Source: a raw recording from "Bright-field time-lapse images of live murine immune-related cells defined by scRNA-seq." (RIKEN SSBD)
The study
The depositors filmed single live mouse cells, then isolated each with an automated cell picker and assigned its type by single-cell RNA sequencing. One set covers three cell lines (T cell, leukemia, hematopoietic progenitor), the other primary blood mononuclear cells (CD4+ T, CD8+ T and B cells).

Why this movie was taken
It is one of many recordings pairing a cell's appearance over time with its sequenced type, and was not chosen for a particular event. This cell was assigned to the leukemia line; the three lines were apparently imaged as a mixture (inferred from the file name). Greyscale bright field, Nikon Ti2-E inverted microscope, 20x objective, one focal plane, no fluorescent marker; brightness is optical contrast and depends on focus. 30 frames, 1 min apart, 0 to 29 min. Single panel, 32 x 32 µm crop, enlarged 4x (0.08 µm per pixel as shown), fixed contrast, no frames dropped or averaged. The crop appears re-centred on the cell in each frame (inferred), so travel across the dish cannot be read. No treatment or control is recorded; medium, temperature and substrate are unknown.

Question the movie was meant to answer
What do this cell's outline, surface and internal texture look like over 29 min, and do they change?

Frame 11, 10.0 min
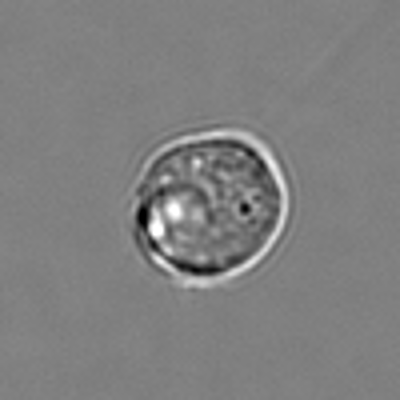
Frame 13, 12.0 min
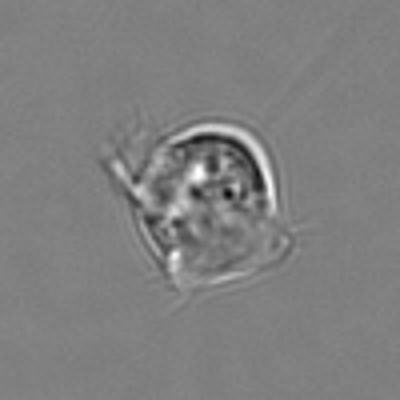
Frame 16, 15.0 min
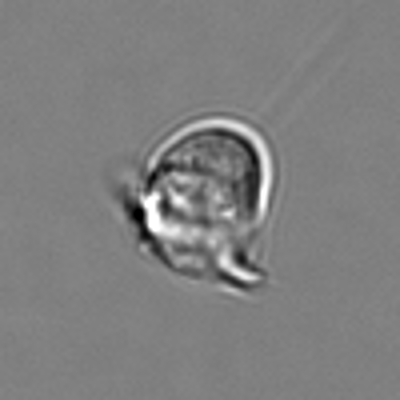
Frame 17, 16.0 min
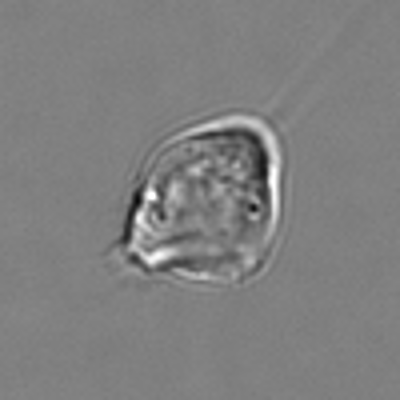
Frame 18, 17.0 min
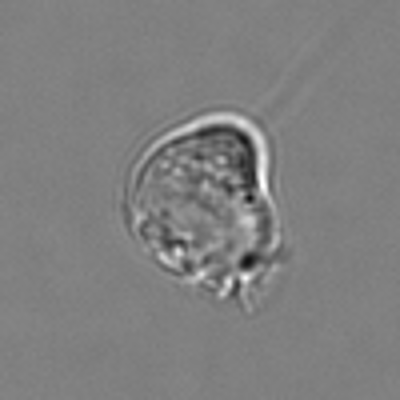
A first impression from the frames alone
Some apparent rounding may be the cell turning its ruffling end along the optical axis. Seen: when the outline becomes compact at 10 and 25 to 26 min, strong bright folds or a lens-like region appear inside it, and full protrusions return a minute later. The compact outlines get smaller, about 12.5 µm across at 10 min, about 12 µm at 20 min and 10 by 11 µm at 26 min. Inference: a sphere going from 12.5 to 10.5 µm would lose about 40 percent of its volume, unlikely here in 16 min, so at least the 26 min cell probably extends in depth. A tethered cell swivelling until its ruffle points toward or away from the lens would give a compact outline, internal folds and a fast return, with little real retraction. The 20 min rounding keeps its process in plane and fits true retraction better. This challenges the summary's reading of repeated tension-driven rounding.

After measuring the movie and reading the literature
Compact cell outlines may hide out-of-plane ruffles
In both moments when this restless leukemia cell looked compact with bright folds inside, a granule in its body barely moved, so the cell probably did not flip end-on; its ruffles may instead have lain above or below the plane of focus, which this movie cannot prove.

Without depth imaging, no one can say from this movie whether the ruffle left the focal plane or was withdrawn. What can be tested is whether the whole cell turned, and here the evidence leans against the first reader's mechanism, in one cell and two events.

The cell is held on one side by a thin straight line, probably a tether or retraction fibre, and ruffles on the other. Its smaller outlines carry more internal contrast: 7 of the 10 smallest frames are among the 10 most contrasted, against about 3 expected, and the relation survives a measuring disk of fixed size, detrending and removal of the strongest frames. The exceptions matter: at 27 to 29 min the cell is small with ordinary contrast. The coupling is also negative in all five other movies and significant after detrending in two, one being a progenitor cell without large ruffles. Part of it may simply be that a smaller, thicker cell refracts more. The claimed 40 percent volume loss becomes about 20 percent under four boundary choices.

Granules inside the cell give the best test of turning. At 9, 10 and 11 min a dark vesicle keeps its relative distance from the body's inscribed centre (0.45, 0.48, 0.43 of the radius), where a large turn out of plane should usually foreshorten it. From 24 to 27 min a bright granule makes its three smallest steps. Against this, the same granule moves over 2 um just before and just after that event, its identity at 25 to 26 min is uncertain, and centroid-based distances allow tilts up to about 40 degrees. A granule near the rotation axis would also miss a turn. The tether stays on the same side in all frames.

The account I prefer, at about 55 percent, is that ruffles rise out of focus or fold over the body and appear as bright bands. A neighbouring cell overlapping others in another movie shows a similar bright interior, and preserved rim and texture argue against whole-cell defocus. Retraction with crumpled membrane remains a serious rival, particularly at 10 min; another leukemia cell rounds without comparable folds. I considered a backward ruffle sweep at 23 to 26 min, but equally large shifts of fold position occur in ordinary frames, so it is only a possibility.

Free-standing sheets that are hard to see in two-dimensional views are established in HL-60 cells (PMC5614560), and collapsing, unfurling ruffles in epithelial cells (PMC8042924). The record is silent. What remains is a modest caution about reading rounding from one focal plane.

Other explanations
1. Large whole-cell swivel (60-90 degrees; first reader). For: central folds, fast return; granule jumps at 23-24 and 27-28 min. Against: fiducials stable within 2 of 2 events, no foreshortening at 10 min by inscribed circle, tether unmoved in side. About 12%. Tilts up to about 40 degrees are not excluded (centroid-based foreshortening).
2. True retraction and contractile rounding, folds being crumpled membrane. For: 10 min is the roundest frame (axis ratio 0.91); plate4_54 rounds without comparable folds. Against: large coherent bands at 24-26 min. About 25%, likelier at 10 min.
3. Generic optics: a smaller, probably thicker cell refracts more and shows more contrast, with no ruffle needed. For: negative coupling in 5 of 5 other movies, including a progenitor without large ruffles. Against: does not explain discrete moving bands, nor 27-29 min, small with ordinary contrast. May explain part of the correlation.
4. Focus drift: rim and texture preserved. About 5%.
5. Fast volume loss: the corrected 20% is within what unknown height and segmentation could give; unlikely.

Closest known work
Nearest: PMC5614560 (passages opened), lattice light-sheet of HL-60 neutrophil-like cells: free-standing thin sheets and rosettes, "not easily identified in two-dimensional projections"; cites cells viewed tilted by 90 degrees and ruffles peeling back from the leading edge. Same: leukemia-derived leukocyte, sheets misread in 2D. Differs: human line, fluorescence, measured depth, no test of compact outlines. Left as new: only a granule-based check, in one mouse cell and two events, of whether apparent rounding is whole-cell turning.
PMC8042924 (passages opened): Rac1-driven dorsal ruffles in RPE1 cells lift off, collapse to bright folds and unfurl. Differs: adherent epithelial cells, optogenetic drive.
PMC9763939 (passages opened): confined B-leukemic lines with uropods and dynamic protrusions; no depth question.
PMC11520405 (passages opened): out-of-focus events in label-free immune-cell movies as a technical problem.
PMC4807848 (abstract only): excess membrane stored in protrusions during rapid rounding; bears on rival 2.
PMC5349612 (abstract only): label-free rotation tracking of rolling cells by surface features.

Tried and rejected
First segmentation failed on ruffled frames (12, 17 min), replaced in a check. Protruded area vs contrast: weak (-0.34, not significant detrended). Tether angle as swivel readout: rejected at 24-26 min, fit hit its search limit. Directional fold sweep as evidence: withdrawn, since equal jumps occur in ordinary frames. Inscribed-circle centre is unstable in irregular frames (2-4 min), so early steps there (up to 2.96 um) inflate the vesicle's maximum, not its median. plate10_53 granule, frames 1-11: wanders about 3 um but stays left of centre; suggestive only.

